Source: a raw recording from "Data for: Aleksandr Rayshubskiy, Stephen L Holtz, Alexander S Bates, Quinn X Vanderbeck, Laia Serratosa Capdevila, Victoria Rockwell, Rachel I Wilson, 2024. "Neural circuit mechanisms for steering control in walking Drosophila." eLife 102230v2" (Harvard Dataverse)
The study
The authors study how neural circuits control steering in walking Drosophila. This part of the deposit is two-photon volumetric imaging of the central complex: 177 trials of 60.5 s from four experimental and four control flies. Labels suggest pump puffs, presumably of ATP, meant to activate P-EN1 neurons through the ATP-gated channel P2X2.

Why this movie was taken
It is one control trial, nobody chose it for what it shows, and it may be uneventful. The inferred genotype has GCaMP6f in E-PG compass neurons (60D05) and a P2X2 transgene without a P-EN1 driver. Top: green is channel 1 (inferred GCaMP6f), magenta the red detector (source unknown). Bottom: green dF/F of the same field, black-red-yellow-white for 0 to 1.0, relative to each pixel's 20th percentile. 250 frames, 0.2421 s apart. Inferred puffs at 4.2, 11.1, 19.9, 31.5, 42.2, 49.3 and 57.0 s; substance, dose and site unrecorded. Each frame averages 3 volumes of 16 planes, so depths overlap. Spatially smoothed, no motion correction: brain movement can change dF/F, and mottling in dim areas may be noise. Neuropil, orientation and scale are unknown; walking is not shown.

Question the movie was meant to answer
Does the green signal change over the trial, where, and does any change bear a relation to the puff times in a control fly?

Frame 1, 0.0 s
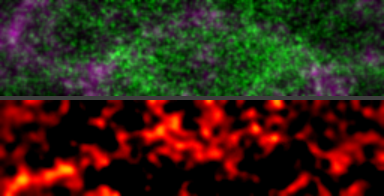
E-PG neurons are the fly's compass cells. Other work shows that their spiny arbors tile the ellipsoid body, a ring, where one bump of activity roughly 100 degrees wide tracks heading, and that their axons carry it to the protocerebral bridge and to the gall on either side (PMC5440168, PMC6386519). In the bridge, P-EN neurons combine heading with turning signals and project back to the ellipsoid body with an offset, pushing the bump round as the fly turns. P2X2 lets ATP open a cation channel and depolarize any cell expressing it. Without a P-EN1 driver, puffs should not directly activate P-EN1, so this control tests for leaky expression, ATP or pressure effects, and spontaneous compass activity.

Before the first inferred puff, the E-PG processes show no clear single bump. GCaMP6f outlines an arch around a dimmer centre, with two bright flanks and thin processes leaving it outward and upward. That best fits an ellipsoid body seen obliquely and cut off below, with the outward strands probably axons bound for the gall, though the neuropil is unconfirmed. Brightness here reflects indicator amount as well as calcium. Both flanks show little dF/F. The moderate patches near the crown and beyond one flank could be calcium, noise or brain movement, and one frame cannot separate these.

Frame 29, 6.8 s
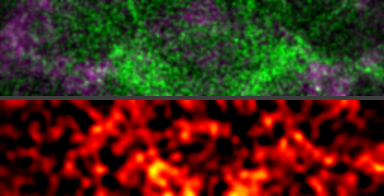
The E-PG neurons produce a first localized patch of activity well after the first puff. At 4.2 s the puff arrives and both flanks stay dim and patchy through 5.6 s. GCaMP6f dF/F then appears at the lower edge beside the flank from which the brighter outer strand leaves (the strand-side flank) at about 5.8 s, broadens between the flanks by 6.3 s, and at 6.8 s is breaking into patches on either side of the midline. Its centre has moved from the strand side toward the opposite flank in under a second. In a ring, that is what part of a compass bump passing through would look like, although this one is weak and soon fragmented.

A link to the puff is weak. In a fly of the same deposit with P2X2 in P-EN1, E-PG fluorescence starts climbing within about 0.5 s of every puff; here nothing happens for over 1.5 s, so direct gating fits poorly, although slow ATP diffusion or indirect input remains possible. The flank opposite the strand also rose at 1.5 to 2.4 s, before any puff, so the system fluctuates on its own. What does follow the puff promptly, at 4.6 to 4.9 s, is a sideways jolt of the whole tissue by about 1% of the field width, seen in both detectors and over before the patch appears.

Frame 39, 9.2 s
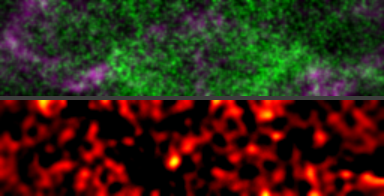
The E-PG patch fades, lasting longest on the side away from the strand. At 7.3 s dF/F is still strong in the inner, lower part of that flank while the strand-side patch is breaking up; by 8.0 s both are mostly gone, and at 9.2 s the opposite flank is nearly dark. Because the strand side rose first and the opposite side fades last, this fits weak activity crossing part of the ring better than two copies of a bump rising and falling together. Its disappearance is harder to read: the bump may have moved into a part of the ring that is dim or outside the field, or E-PG drive may have dropped, with calcium pumped out and GCaMP6f unbinding within about a second. A brief depth shift could look similar.

The outer strand lights along its length at 7.3 and 7.5 s, then darkens by 8.0 s as the tissue shifts sideways. Sharp, edge-following changes like this report small movement. The hot spot between the flanks at 9.2 s is no more than flicker. No puff falls here, so the fading bears only on how long the rise lasted: briefly.

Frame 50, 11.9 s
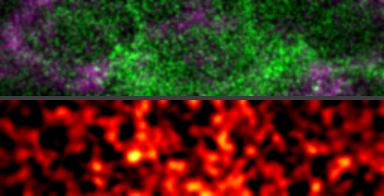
The E-PG processes produce a second localized rise, and it starts before the second inferred puff, so the puff cannot have triggered it. GCaMP6f dF/F is lowest across the inner flanks at 9.7 and 10.2 s, then weak signal refills them by 10.7 s. A stronger patch appears between the flanks at the lower field edge at 10.9 s, just before the 11.1 s puff, peaks at 11.4 s, about 5 s after the 6.3 s peak, and fades by about 12 s as a modest rise spreads into the flank opposite the strand. ATP could have boosted the later part, but onset before the puff favours spontaneous compass activity. The patch drifts only slightly toward that flank, so movement of a bump is not established here.

The low at 9.7 to 10.2 s is probably not a fall in E-PG drive. The whole tissue sits displaced sideways at just those times, in step with the bright outer strand, and moves back as the flanks refill.

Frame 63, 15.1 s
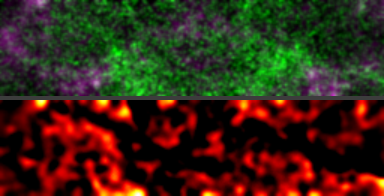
The E-PG processes show no sustained response in the four seconds after the second inferred puff; through 14.1 s, GCaMP6f dF/F stays weak and scattered in both flanks. At 14.6 s the flank opposite the strand brightens in its inner, lower part, just after a thin process entering it from above stands out at 14.1 s. The strand-side flank does not join in. A single ellipsoid-body bump would be one-sided like this, so the rise could be a weak bump on that side of the ring, though it is too brief to follow.

By 15.1 s most of that rise has gone, except at the lower edge. GCaMP6f could decay substantially in half a second, so a brief calcium transient is possible. But the tissue shifts sideways at 14.1 and again at 15.1 s, when signal gathers along the field edges and much of the centre goes dark, as it did at 10.2 s. The dark centre is therefore better explained by displacement than by a loss of activity, while the flank's rise falls between the two shifts and survives correction for them. The 3.5 s delay argues against direct P2X2 gating.

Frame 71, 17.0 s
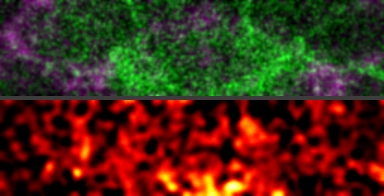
E-PG activity makes a third localized rise between the flanks, and this time it clearly moves. GCaMP6f dF/F gathers at the lower field edge beside the strand-side flank at about 16.0 s, strengthens there through 16.5 s, crosses the middle by 17.0 s and is heading into the opposite flank. Such directed travel is more convincing than flicker and is what a compass bump does when the fly turns, P-EN input exciting the leading side while inhibition suppresses the trailing side; walking is not shown, so the turn is inferred. Wider weak signal in dim tissue at 17.0 s suggests noise or optical change also contributes.

The peaks at 6.3, 11.4 and 17.0 s are about 5.1 and 5.6 s apart, whereas puffs fell at 4.2 and 11.1 s only. The outer strand is lit at 16.3 and 16.8 s while this rise grows, so the opposition between strand and flanks seen earlier does not hold here. With the last puff almost six seconds past and the next still ahead, spontaneous activity fits better than ATP gating.

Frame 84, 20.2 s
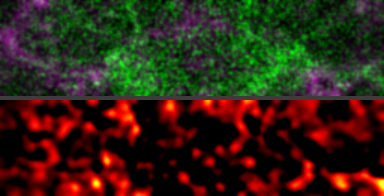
The moving E-PG rise passes into the flank opposite the strand and weakens. GCaMP6f dF/F lingers between the flanks at 17.5 s and has left the lower edge by 18.0 s, while a modest, patchy rise persists higher in the opposite flank until about 19.4 s. This is the place a bump carried on in the same direction would reach, but the signal is close to the noise and its further path cannot be followed.

At 20.2 s, about 0.3 s after the third inferred puff, signal drops across the inner flanks and the region between them. That is opposite to the excitation expected from leaky P2X2 in E-PG neurons. The whole tissue is displaced sideways in both detectors at that moment, and the same dark centre with lit margins accompanied similar shifts at 10.2 and 15.1 s without a puff immediately before. Brain movement, probably with some change of depth, therefore explains the dip better than puff-driven inhibition. The puff's pressure may have caused this particular shift, but a weaker one at 19.4 s preceded it.

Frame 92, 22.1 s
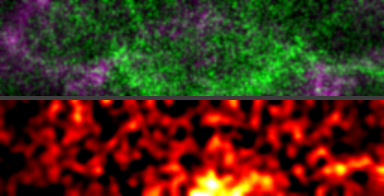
E-PG activity rises strongly between the flanks and again moves from the strand side toward the other. GCaMP6f dF/F appears at the lower field edge beside the strand-side flank at 21.1 s, reaches the top of the scale by 21.9 s, and at 22.1 s is still bright with its peak nearer the opposite flank. The direction matches the rise at 17.0 s, so a compass bump moving along the lower arc of the ellipsoid body is a better reading than a burst in place, although the structure is cut off by the field edge.

The rise begins about 1.2 s after the third puff, slow for direct P2X2 gating though compatible with ATP diffusion or indirect input. But this is the fourth such rise at intervals of about 5 s, on time with a rhythm already running before the puff, so spontaneous activity explains it without one. Red landmarks stay nearly in place, arguing against a large sideways shift, but the outer strand brightens too, so depth movement could contribute. The 20.2 s dip partly refills by 20.4 s, making sustained puff-driven inhibition unlikely.

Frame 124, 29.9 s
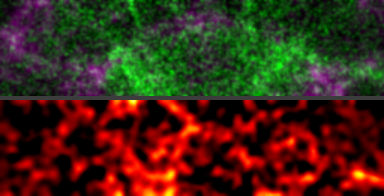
The E-PG bump finishes one pass and begins a stronger one. After 22.1 s dF/F keeps moving away from the strand, lying beside the opposite flank at 22.6 s and low within it by about 23.5 s, where a modest rise remains to 24 s. The journey takes about 2 s, so this episode moved on before it faded. GCaMP6f then returns on the strand side at 26.0 s, passes the top of the scale by 27.2 s, slides toward the opposite flank as it weakens, and has left the lower edge by 28.7 s. A modest rise follows in that flank at 29.9 s. The 27.2 s peak comes about 7 s after the third puff and 4 s before the next, about 5 s after the previous peak, so it looks spontaneous.

At 27.2 s the strand-side flank also brightens higher up, while the tissue is nearly still. A bump about 100 degrees wide, as described elsewhere (PMC5440168), would reach up that side of the ring as well as along the bottom, so a single broad bump can explain both parts. Sideways shift explains the rise poorly; a contribution from depth movement remains possible.

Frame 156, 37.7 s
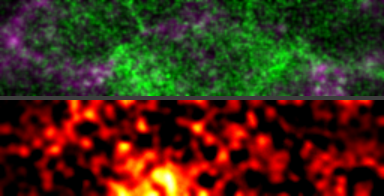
The E-PG bump makes two further passes in the same direction, and the puff starts neither. The patch is already strong beside the strand-side flank at 31.3 s, just before the fourth puff at 31.5 s, after first showing weakly at 31.1 s. It saturates the dF/F scale by 31.6 s, then slides across the region between the flanks, reaching the opposite flank's inner edge at 32.6 s and its lower part by 33.8 s, before the lower edge clears by 35.0 s. This travels stepwise over neighbouring tissue, as expected when P-EN input pushes a compass bump during a turn, and it argues against separate bursts.

A second pass begins weakly on the strand side at about 35.9 s, crosses by 37.1 s and lies bright in the opposite flank at 37.7 s, where raw GCaMP6f is brighter too. It began more than 4 s after the puff, and its crossing came about 5 s after the preceding one, the same spacing as the crossings since 6.3 s. ATP could have boosted the 31.5 s rise once it was under way. The entering process and strand change little at 37.7 s, so a calcium rise is convincing there. Patches are never seen travelling back toward the strand, so the bump more probably goes round the ring than swings to and fro, although its return is not visible.

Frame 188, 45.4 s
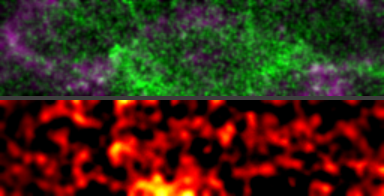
The E-PG bump enters again from the strand side, before the fifth puff. The previous patch leaves the opposite flank by 38.9 s and 40.3 s is quiet, but GCaMP6f dF/F rises at the strand-side flank's inner, lower edge from about 41.1 s and tops the scale at 41.5 s, 0.7 s before the puff. The puff therefore cannot have started this pass, which again comes about 5 s after the last.

The bump crosses the middle at about 42.2 s, as the puff arrives, and by 42.8 s, 0.6 s after it, the strongest signal already lies toward the opposite flank. It occupies that flank weakly by 43.5 s. Patchy signal stays in that flank, with a small rise low beside it at 45.4 s, so the bump probably lingers on that side of the ring, weakened, rather than vanishing. A compass bump shifting as the fly turns fits this order better than separate bursts. ATP could have altered its strength, but it neither reverses nor visibly hastens it.

The strand, entering process and strand-side flank's upper margin light as thin lines at 42.8 and 44.2 s, suggesting a small displacement. No abrupt jolt follows this puff, and the patch travels several times farther than the tissue, so movement cannot produce the crossing.

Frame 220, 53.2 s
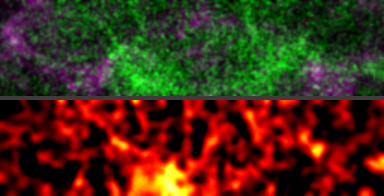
The E-PG bump makes two more passes, both from the strand side to the opposite flank, so its direction does not alternate. The weak patch left beside the opposite flank at 45.4 s is replaced, not reversed: a new one rises at the strand-side edge from about 46.0 s, peaks at 46.7 s, crosses by 47.4 s and leaves a modest rise higher in the opposite flank until 48.6 s. After near-quiet samples the next appears on the strand side at 51.3 s, is strong at 52.0 s, and lies in the opposite flank at 53.2 s, where raw GCaMP6f is also brighter. When one side is bright the other is weak, as expected if broad inhibition allows only one bump. Repeated one-way passes suggest steady turning one way, or a surrounding that rotates; neither is shown.

Red landmarks barely move between 52.0 and 53.2 s, so sideways displacement explains the crossing poorly.

The sixth puff, at 49.3 s, falls between passes. No rise follows at 50.5 s; the next starts almost 2 s after the puff, and about 5 s after the previous pass, so it comes when the running rhythm would bring it and needs no help from the puff.

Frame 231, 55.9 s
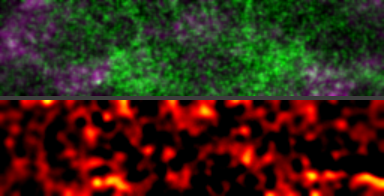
The E-PG bump completes its pass in the flank opposite the strand and fades there over about a second. GCaMP6f dF/F fills that flank's lower part and reaches up it at 53.5 s, stays strong at 53.7 s, and only scattered patches remain by 54.2 s; a weak excess lingers higher in the flank for a little longer. The strand-side flank does not take over through 55.4 s. Earlier passes also ended here, so this looks like a bump moving on round the ring into tissue where its signal is dim or out of view, and weakening as it goes. A compass bump usually persists when a fly stops turning, so a lapse in drive is possible but would have to recur at the same place each time. The outer strand holds nearly still during the loss, making sideways movement a poor cause.

At 55.9 s the centre darkens while the strand and outer flank margins light along their lower sides. The strand itself sits lower, so the tissue has probably shifted. This comes over 6 s after the sixth puff and 1.1 s before the seventh, so the similar dip at 20.2 s needs no puff-driven inhibition to explain it.

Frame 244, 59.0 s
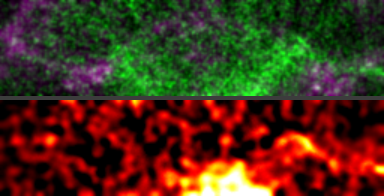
The E-PG bump returns between the flanks as the seventh puff arrives, and this time it stays. The region is quiet at 56.9 s; a small patch of GCaMP6f dF/F appears at the lower edge in the next frame, at 57.1 s, and a strong band lines the edge at 57.3 s. By the stated frame spacing these late labels run up to 0.2 s behind the 57.0 s puff clock, so the first patch is simultaneous with the puff and cannot be placed after it. Activity then holds for at least 1.7 s, broadening by 58.6 s and leaning toward the strand-side flank by 59.0 s, where raw GCaMP6f is brighter too. Unlike most earlier passes it starts near the middle and pauses there, as a bump would if the turn slowed.

Leaky P2X2 or rapid indirect input could strengthen it, but it comes 5 to 6 s after the previous onset, close to when another pass was due, and the fourth puff likewise met a rise already under way. In a fly with P2X2 in P-EN1 every puff is followed by a far larger rise, so coincidence remains likely here. The tissue jolts sideways at 57.3 s and the strand sits lower, the wrong direction to lift tissue in from below, though depth movement is possible. The strand-side flank's upper, outer margin also brightens at 59.0 s, but its thin shape suggests displacement.

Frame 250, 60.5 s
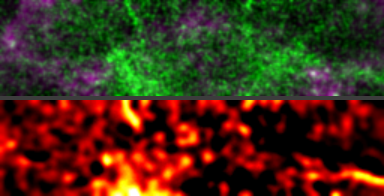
The E-PG bump completes its last pass, moving once more from the strand side to the opposite flank. From near the strand-side flank at 59.0 s, GCaMP6f dF/F broadens into two lobes at 59.3 s. It lies mostly on the other side by 59.5 s, then moves more slowly into the flank away from the strand by 60.3 s, where raw GCaMP6f also brightens as the first side dims. Turn-driven P-EN input exciting the leading side while inhibition suppresses the trailing side could produce this. Landmarks move far less than the signal, although the strand and a thin process light sharply at 60.5 s, suggesting some late displacement.

This is the clearest of a series. From 6.3 s onward eleven rises recur low between the flanks about every 5 s, and whenever a patch can be followed over a distance it travels this way and never back. A bump carried repeatedly round a partly cut-off ellipsoid body explains that well, at roughly 70 degrees per second if each cycle is one full turn, though the return across the upper arc is not seen. The rises keep their rhythm with and without puffs, so ongoing compass activity best explains this trial; occasional puff effects on strength remain possible.

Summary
E-PG neurons carry the fly's heading. In other work, one activity bump tracks heading round the ellipsoid body, and P-EN input shifts it as the fly turns (PMC5440168). Here GCaMP6f outlines an arch with a dim centre, best read as an ellipsoid body cut off below, with outward strands that are probably axons to the gall (PMC6386519); the neuropil remains unconfirmed. Eleven E-PG rises recur low between the flanks, peaking near 6.3, 11.4, 17, 22, 27, 32, 37, 42, 46.7, 52 and 58.6 s, about 5.2 s apart on average. The early ones are weak (dF/F about 0.3 to 0.5 averaged over the patch) and later ones stronger (up to about 0.9), while the rhythm hardly changes. The clear ones start on the strand side and cross to the opposite flank in about 1 to 2 s, and no clear return crossing is seen. That is best explained by a compass bump repeatedly carried one way round the ring. Its return across the upper arc is not visible, so complete rotations are inferred. Sideways tissue shifts explain many sharp, thin changes and the dark-centre dips at 10.2, 15.1 and 20.2 s, and probably the weaker one at 55.9 s; depth movement could contribute elsewhere.

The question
Yes, GCaMP6f signal changes, most strongly at the lower field edge between the flanks and then in the flank opposite the strand. The puffs are not needed for it. Rises began before the second, fourth and fifth puffs and together with the seventh; those after the first, third and sixth reached half height about 1.6 to 1.9 s later, when the running rhythm would bring them anyway. Rises came as regularly, at 17, 27, 37 and 46.7 s, with no puff in the preceding 3 s. Signal did tend to be higher just after puffs than at most shifted times, but with seven puffs, a rhythmic signal and time windows chosen afterwards this is weak evidence, and occasional effects on strength cannot be excluded. In one fly with P2X2 in P-EN1, all five puffs were followed within about 0.5 s by a far larger rise, unlike here. Some puffs, clearest the first, were followed by a sideways jolt of the tissue, so pressure may move the brain.

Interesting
1. The E-PG rises come about every 5 s and sweep one way. I am fairly confident of the rhythm and direction: another trial of this fly shows crossings both ways, so the field of view does not impose them. Steady turning, at about 70 degrees per second if each cycle is a full turn, or a rotating surround could drive this. Ball rotation and any visual stimulus aligned to bump phase, with the whole ring in view, would test it.

2. E-PG activity nearly disappears between passes, usually after reaching the flank opposite the strand. The bump probably continues through dim or unseen parts of the ring, though its strength may also fall. Total activity summed round a fully imaged, motion-corrected ring would separate these.

3. The rises strengthen, most clearly from about 27 s, without becoming more frequent. Red-detector and upper-field GCaMP6f brightness stay steady, so bleaching or gross depth drift is an unlikely cause. Arousal, faster walking or accumulated puffs could raise bump strength; my confidence is low. Walking speed, no-puff and vehicle-puff trials, and a calcium-insensitive reference in the same neurons would help.

